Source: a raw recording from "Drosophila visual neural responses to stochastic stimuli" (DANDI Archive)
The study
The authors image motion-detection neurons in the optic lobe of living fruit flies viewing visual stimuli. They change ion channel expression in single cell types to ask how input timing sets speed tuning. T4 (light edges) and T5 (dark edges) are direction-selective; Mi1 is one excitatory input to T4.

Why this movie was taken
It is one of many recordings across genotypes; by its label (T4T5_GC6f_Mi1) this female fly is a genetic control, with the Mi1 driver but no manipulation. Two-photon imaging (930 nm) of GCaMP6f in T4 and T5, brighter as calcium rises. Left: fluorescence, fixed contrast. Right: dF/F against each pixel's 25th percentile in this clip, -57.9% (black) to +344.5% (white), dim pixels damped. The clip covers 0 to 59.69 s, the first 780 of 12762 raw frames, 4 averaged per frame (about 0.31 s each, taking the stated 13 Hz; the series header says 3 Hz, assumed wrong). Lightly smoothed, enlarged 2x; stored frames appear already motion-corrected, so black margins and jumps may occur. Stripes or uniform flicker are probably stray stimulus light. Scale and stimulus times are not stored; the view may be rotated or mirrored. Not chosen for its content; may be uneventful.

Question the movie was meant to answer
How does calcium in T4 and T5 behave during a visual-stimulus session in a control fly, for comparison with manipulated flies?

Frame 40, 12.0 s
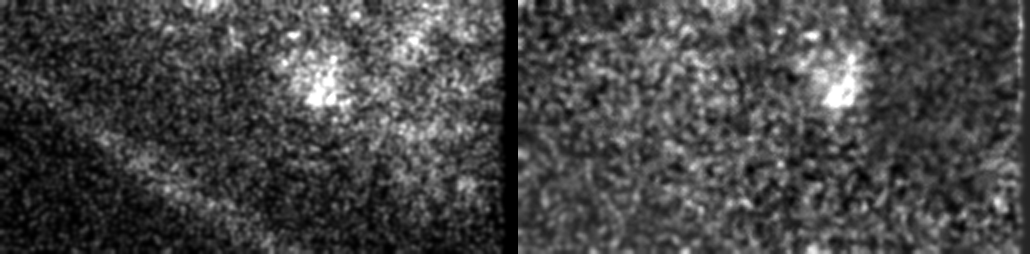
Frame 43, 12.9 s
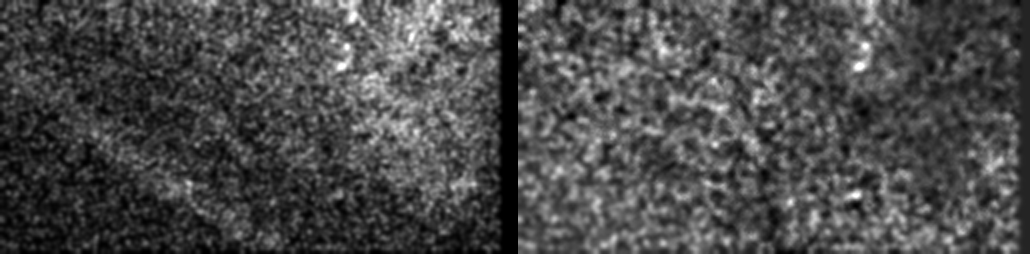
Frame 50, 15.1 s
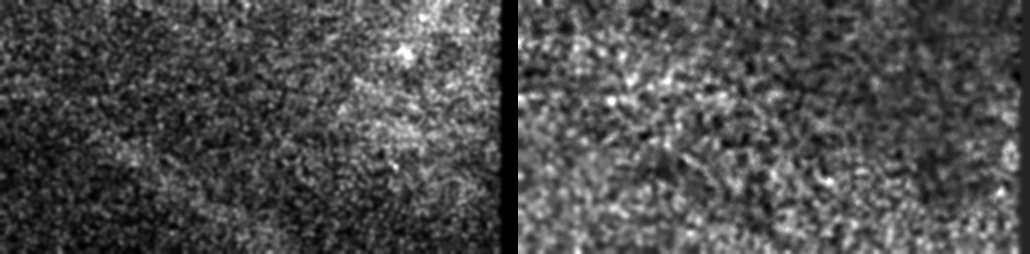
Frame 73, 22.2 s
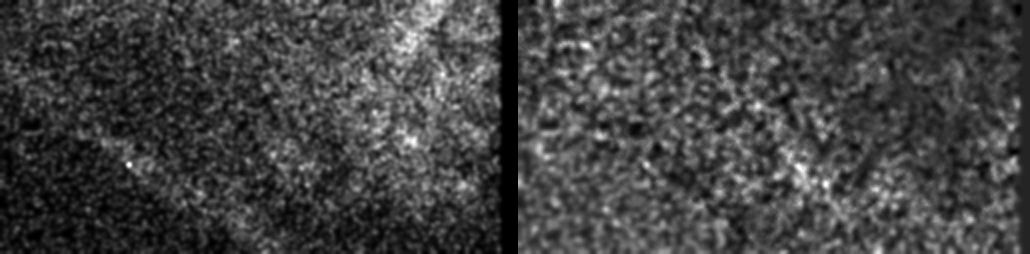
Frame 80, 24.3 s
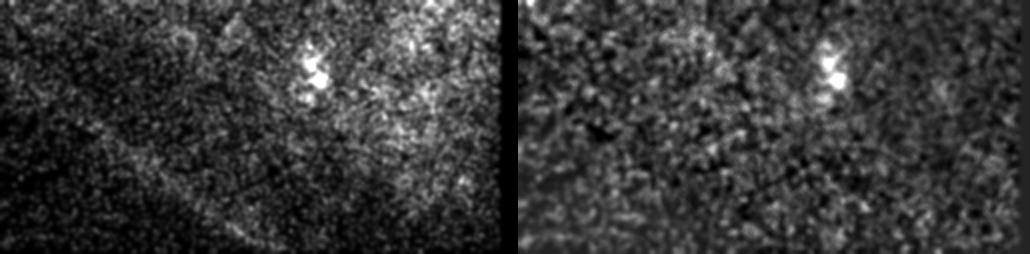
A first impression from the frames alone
Opposite passages seem to use two neighbouring parallel tracks, with brightening and dimming sharing a track: possible direction layers. Seen: active sites in the two passages away from the band (11.7-12.9 s light rising, 23.7-24.3 s light falling) lie along one oblique line next to the brighter neuropil. The main sites in the two passages toward the band (33.8-35.1 s rising, 46.5 s falling) lie along a roughly parallel line farther from that neuropil, offset by about one cluster width as read by eye. The 24.3 and 46.5 s clusters show the offset at about the same level along the tracks. Known: T4 and T5 terminals of the same preferred direction share a lobula plate layer, and opposite directions occupy neighbouring layers. Inference: direction may select the track and contrast polarity may not, so adjacent layers could be visible in one minute without a stimulus record. The notes report the reversed path but not the separated tracks. Caveats: one passage per polarity and direction, and the late near-band sites fall closer to the first track.

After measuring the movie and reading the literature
Opposite motion directions light neighbouring fly brain strips
In this fly, and in 3 of 5 others checked, light and dark passes travelling one way activate one strip of nerve endings and passes travelling the other way activate a strip beside it, as expected from the known direction layers of this brain region.

Not testable here: the stimulus direction, the layer and the cell type, since there is no stimulus log, marker or depth series. What follows separates what was seen from what is inferred.

T4 and T5 terminals fill the lobula plate in layers, each preferring one direction and fed by light-edge (T4) and dark-edge (T5) cells. The first reader suspected that this layering shows in one minute of recording.

Seen. The background rises, falls, rises, falls and begins to rise again. In each of the 4 complete changes, calcium clusters move through the weakly labelled region. In the first rising and first falling pass they climb away from the band along one strip; in the second pair they move toward it along a strip about 13-20 native pixels aside. Polarities within a direction differ by at most 6 pixels. Frames shift by at most 0.7 pixel. Pixel preferences from light passes predict those in dark passes: r = 0.67 in the box, 0.61 in the whole frame, 0.73 with the roles swapped.

Seen, but weaker. Strip B also responds to the first light pass almost as much as to its own dark pass. Mask overlap hardly separates L2-D2 from L1-L2. The truncated third light pass has its site on the first strip, but its pixel classes differ little. Near the band, late sites of the second direction lie across the first axis, so the tracks are parallel only over part of their length.

Other flies. The light-to-dark prediction holds in 3 of 5 movies, one with slo overexpression in Mi1; it is ambiguous in one and absent in the Mi4 tetanus toxin fly. I do not read the absence as a phenotype: one fly, another plane. Offsets were not reliably measured in these flies, and their strip order is mostly reversed, which is unexplained.

Inferred. The simplest cause is neighbouring direction layers, each receiving T4 and T5. The band brightens in 3 of 3 light passes and little in 2 of 2 dark ones, as T4 dendrites should. That the two layers are 1 and 2 is a further step. A different visual position for each direction remains a weak rival.

Processing. Frame averaging and smoothing blur clusters but would not separate passes by direction; the 60 s excerpt is why each condition occurs once.

The source paper could not be read. The nearest opened paper, PMC7069908, already states that adjacent layers carry opposite directions and that ON and OFF cells share layers. The observation stands, in one fly with 4 passes, and the result is textbook.

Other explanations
1. Sample motion: shifts were at most 0.7 px against about 16 px. Slow z drift was not tested separately; L3 returning to strip A (one site) speaks against it. About 0.02.
2. Noise or patchy random activation: opposed by the held-out tests and 3 of 5 repeats. About 0.02.
3. Polarity sets the strip: opposed by checks, though a weak polarity component exists (r = 0.21). About 0.01 as the main cause.
4. The two directions covered different visual positions, giving a retinotopic offset inside one layer. Not testable without the log. The reversed travel order over an overlapping stretch weakens it without excluding it. About 0.04.
5. Early against late in the session (the pairs are also first and second half): L3 lies on strip A by site (+0.3 to +1.0 px; strip 38 against 20), but its pixel classes differ little (41.8 against 36.9). About 0.01.

Processing: averaging 4 frames merges neighbouring sites and could blur travel, and smoothing widens clusters, but neither moves passes about 16 px apart in opposite-direction pairs only. The archive's own motion correction acts on the whole frame and would shift landmarks too. The 60 s excerpt limits repeats and was not chosen for content.

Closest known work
Nearest: PMC7069908 (review, passages opened). T4/T5 activity encodes a different direction in each lobula plate layer, adjacent layers represent opposite directions, and tangential cells get ON and OFF T4/T5 input in joint layers. Same: every element of the interpretation. Differs: known stimuli and averaged repeats. Nothing biological is left as new; only that it can be seen in a 60 s clip without a log.
PMC8769539 (passages opened): GCaMP6f in T4/T5 terminals, ON and OFF edges in eight directions, 14 flies; layers A and B average front-to-back and back-to-front, with topographic tuning maps. Same indicator and place; finer and larger.
PMC5047565 (passages opened): GCaMP5 imaging of T4/T5 terminals with gratings; specific sublayers for four directions. Light against dark edges not seen in the passages read.
PMC5582866 (abstract only): T4 and T5 each have four subtypes for the cardinal directions.
Maisak et al. 2013, Nature: not opened; known through the papers above.

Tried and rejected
A check (automatic axis) went partly against the reading and was judged unreliable: its main-movie axis (154 degrees) was pulled by scattered sites, giving L1-D1 8.6 px, L2-D2 -2.4, L1-L2 18.1 and no D1-D2 bins, with weak L2 and D2 travel (correlations 0.19, 0.20). In rec_15982976 the same-direction L2-D2 difference (-28.6 +/- 18.9) exceeded L1-L2 (-20.4 +/- 3.5). In rec_15982905 the signs were mixed (L1-L2 6.0 +/- 35.6, D1-D2 -16.8 +/- 14.4) and D1 travel had the wrong sign (+2.8, correlation 0.23). In rec_15982183 it agreed (L1-L2 -22.2, D1-D2 -39.8; same direction 12.5 and -4.1). Fixed strips replaced it for the main movie only.

Polarity index across directions: 0.21 main, then 0.38 (15982905), 0.27 (15982315), 0.22 (15982183), 0.62 (15982740), -0.20 (15982976). L3 against the direction index: 0.14, 0.08, 0.12, 0.80, -0.09, 0.42 in the same order, so L3 supports the pairing clearly only in 15982183 and 15982976.

Whole-map correlations agree in main, 15982905, 15982183 and 15982976, and not in 15982315 (same polarity 0.60 above same direction 0.36) or 15982740 (D1-D2 0.70).

